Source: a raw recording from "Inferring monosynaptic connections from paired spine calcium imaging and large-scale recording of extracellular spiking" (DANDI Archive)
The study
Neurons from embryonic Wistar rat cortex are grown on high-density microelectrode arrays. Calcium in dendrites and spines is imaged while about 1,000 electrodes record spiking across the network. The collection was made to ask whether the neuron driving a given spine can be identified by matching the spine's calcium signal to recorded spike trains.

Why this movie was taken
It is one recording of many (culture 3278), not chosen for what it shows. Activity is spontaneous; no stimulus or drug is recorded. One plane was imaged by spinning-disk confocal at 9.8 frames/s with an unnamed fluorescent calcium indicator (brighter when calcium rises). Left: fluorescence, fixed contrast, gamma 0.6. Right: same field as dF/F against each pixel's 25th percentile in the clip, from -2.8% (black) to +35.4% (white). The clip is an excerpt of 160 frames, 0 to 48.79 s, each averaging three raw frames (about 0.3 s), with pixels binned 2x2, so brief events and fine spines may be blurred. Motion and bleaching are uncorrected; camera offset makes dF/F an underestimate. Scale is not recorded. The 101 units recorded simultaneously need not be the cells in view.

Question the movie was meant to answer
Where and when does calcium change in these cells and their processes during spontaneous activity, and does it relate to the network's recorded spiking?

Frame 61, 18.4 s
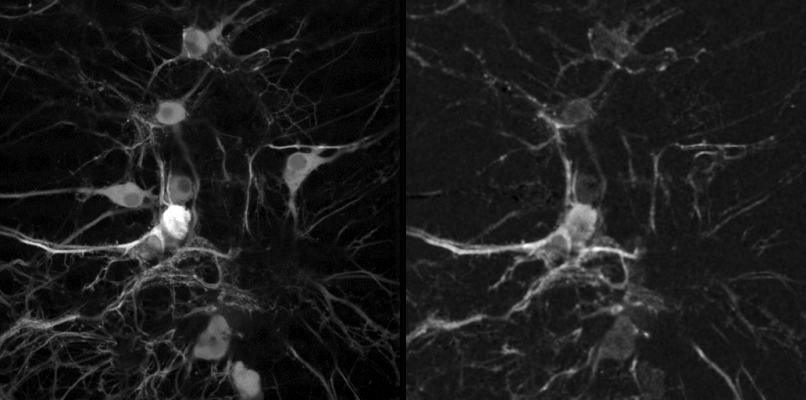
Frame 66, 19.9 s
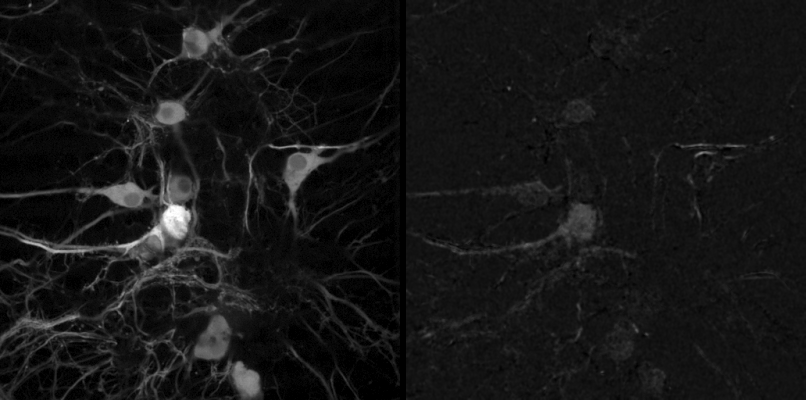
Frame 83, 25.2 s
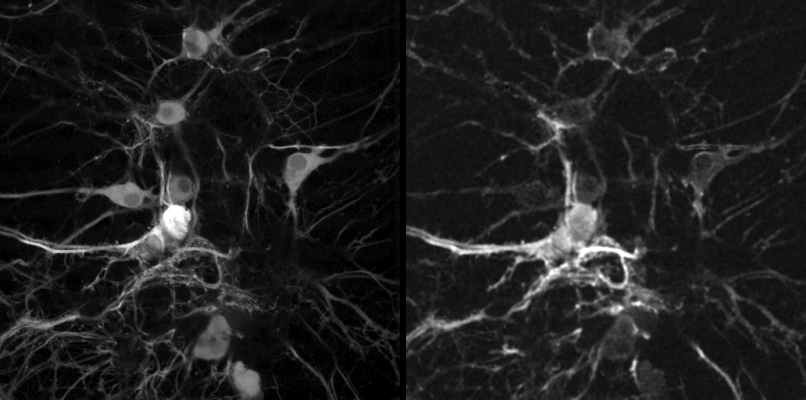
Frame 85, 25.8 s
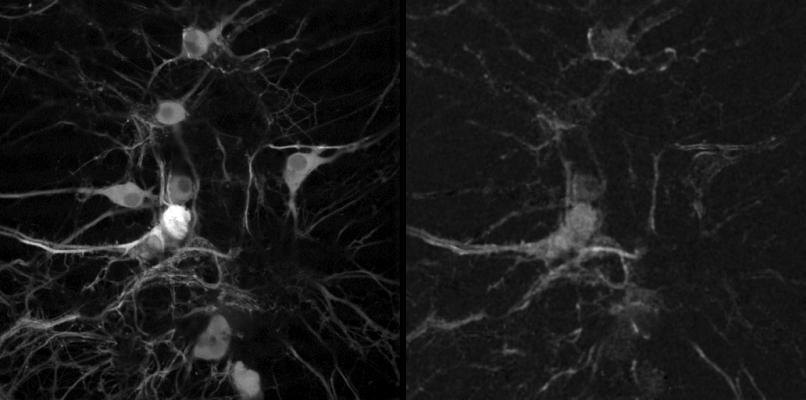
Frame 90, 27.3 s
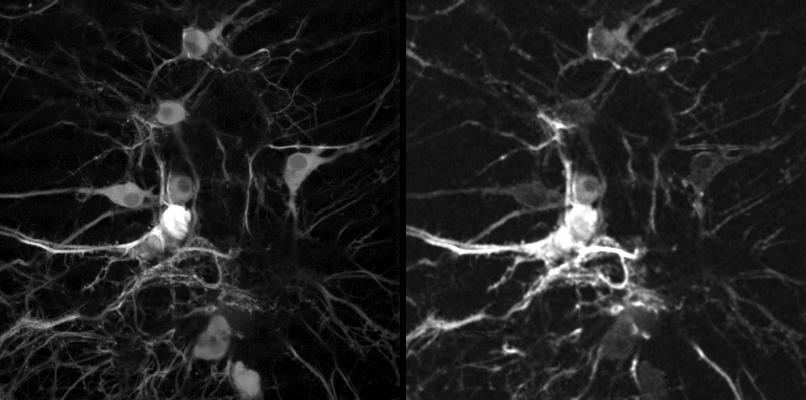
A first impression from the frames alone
The cell beside the bright soma may drop out of some bouts, and the left dendrite may belong to the bright soma. Frames show: at 18.4 and 31.9-33.4 s this cell is a dimmer round disc outlined by bright dendritic material, while the bright soma and left dendrite are strong. At 27.3-30.4 s the same place is filled and mottled. At 34.7 s a thin curved process seems to run from the left dendrite around the dim disc to the base of the bright soma. Inference: the cell joins some bouts and skips others, and the left dendrite's trunk passes over or around it to the bright soma. The notes treat the two as one cluster. A lagging nucleus could also give a ring, but it should even out by 32.2-33.4 s, as the bright soma does.

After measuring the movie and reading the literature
Two touching neurons, two crossing dendrites, separate activity
In one culture, a small cell pressed against a very bright neuron shares most network bursts but takes only a weak part in a few and brightens without its neighbour in a few others, and what looks like one dendrite on the left is two that cross, one following the small cell and one following the bright neuron.

Tests that could not be run come first: no z-stack, fill, unbinned data or assigned spike trains were available, and plain NMF, the reader's proposed test, failed to isolate the cell. Which soma physically owns each dendrite, and why recruitment varies, is therefore untested.

What is seen is one pair of touching cells in one movie. The disc beside the bright soma is dim inside a bright crescent at 18.4 and 31.9-34.7 s, and filled at 25-30 s. Disc and adjoining mottled area act as one cell body: a short lag model links them with R2 0.987, against 0.834 for the trunk. Nuclei against their own cytoplasm give 0.979-0.988, so a lagging nucleus of the trunk's cell does not fit.

The cell shares most bursts. In 3 of 41 trunk onsets (17.2, 28.8, 34.4 s) it nearly drops out. The frames the reader named are reduced responses, with ratios near 0.6. In 4 of 159 steps it rises while the trunk is flat; three are clean, but the same thresholds also give two falls, and at 16.3 s another soma rises too. Ratio scatter is not proof either, because a nucleus/cytoplasm control scatters as much.

The strong evidence is anatomical. The left bundle holds two fibres that lie about 7 px apart, meet near x=100 and swap sides before the cells. In 8 of 8 segments, the upper follows the disc (partial r 0.50-0.64, null maxima 0.18-0.30) and the lower does not; the lower follows the bright soma (0.53-0.85) and the upper does not. Removing the two main solo frames or adding motion changes little. Over 41 onsets the fibre ratio tracks the cell ratio (Spearman 0.72). The bright soma rises with the trunk in all 41 onsets. Both fibres still share a component with a third dendrite, and a hidden third cell as owner of the trunk is not excluded.

Could processing cause it? Averaging three frames and 2x2 binning blur events, which can hide short lags and mix the fibres, but would make them more alike, not different. The confocal plane can mix depths, yet not put the disc's signal on a fibre 90-150 px away. The excerpt limits counts to 49 s. The dF/F baseline does not matter, since traces came from the fluorescence panel, linearised, without saturated pixels.

The biology is ordinary. The nearest paper opened, PMC8815790, already separates neighbouring cells and dendrites by activity; variable recruitment in cultures is in PMC4815764. What remains is an example, and a caution for spine-to-neuron matching: spines on this bundle have two possible parents. The record does not mention the pair; the paper was not found.

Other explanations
1. Disc is a lagging nucleus of the cell that owns rim and trunk. Against: lagged rim or trunk models stop at cross-validated R2 0.83; nuclei against their own cytoplasm give 0.979-0.988; and 8 of 8 segments of a second fibre carry the disc's signal. For: a small nuclear lag exists, relative to the small cell's own cytoplasm, and it exaggerates some 'misses' in the disc centre, as at 31.6 s. 2%.
2. All variation is out-of-focus light. Against: the fibre segments lie about 90-150 px from the cell. For: neighbouring light does enter the disc mask; if proportional to the trunk it is at most about 0.1-0.2 of it (inference from the lowest ratios). 3% as the sole cause.
3. Drift, focus or saturation. Against: adding motion barely changes the fibre result (0.45-0.63) and saturated pixels were dropped. For: slow signal and motion are confounded (motion explains R2 0.50 of the disc trace). 2%.
4. The whole left dendrite belongs to the small cell. Against: lower fibre shows no disc signal in 8 of 8 segments. 2%.
5. The trunk belongs to a third cell behind the bright soma with the same time course. Not excluded without a z-stack; the crescent also runs on downward. About 10%.
6. Low events are dendritic input to the trunk's cell rather than the small cell sitting out a burst. Not separable at 0.3 s and without spikes assigned to cells.

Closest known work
Nearest: PMC8815790, TUnCaT (opened, passages): transients from neighbouring neurons and dendrites contaminate a trace and are told apart by spatial profile and NMF. Same: principle. Differs: automated, aimed at soma traces in vivo; here time courses assign two crossing dendrites to two touching somata.
PMC4815764 (opened, passages): dissociated rat cortical cultures on a 4096-channel array; bursts recruit variable sub-populations. Same: uneven recruitment across bursts. Differs: spikes only, no imaged cell or dendrite.
PMC12578326 (opened, passages): dendrites in hippocampal culture run parallel more than chance, mostly non-sister. Differs: those run without intersecting, these cross; no calcium.
PMC5823956, FISSA (opened, passages): NMF separation including an overlapping soma.
PMC10515957, maskNMF (opened, passages): demixes overlapping somata and dendrites.
PMC1950097 (opened, passages): no measurable delay at the nuclear envelope in hippocampal neurons; bears on rival 1.
Left as new: only this example.

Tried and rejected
Plain NMF with 4 or 6 components did not isolate the small cell, so the test the reader proposed failed on these binned data. Phase correlation gave zero shift, probably locked to fixed pattern, and was replaced by gradient estimates. Raw correlations between masks were near 0.9 throughout and uninformative. Onset-ratio scatter was dropped as a proof because a nucleus/cytoplasm control scatters as much, and it was unstable in other movies. The fixed-row fibre mask mixed both fibres after the crossing. The solo-event count (4 rises, 2 falls) is weak by itself. The vertical dendrite also carries disc-linked signal (0.44) but mixes with another fibre; ownership left open. Could not be run: unbinned 9.8 Hz data, z-stack, single-cell fill, spike trains assigned to cells.

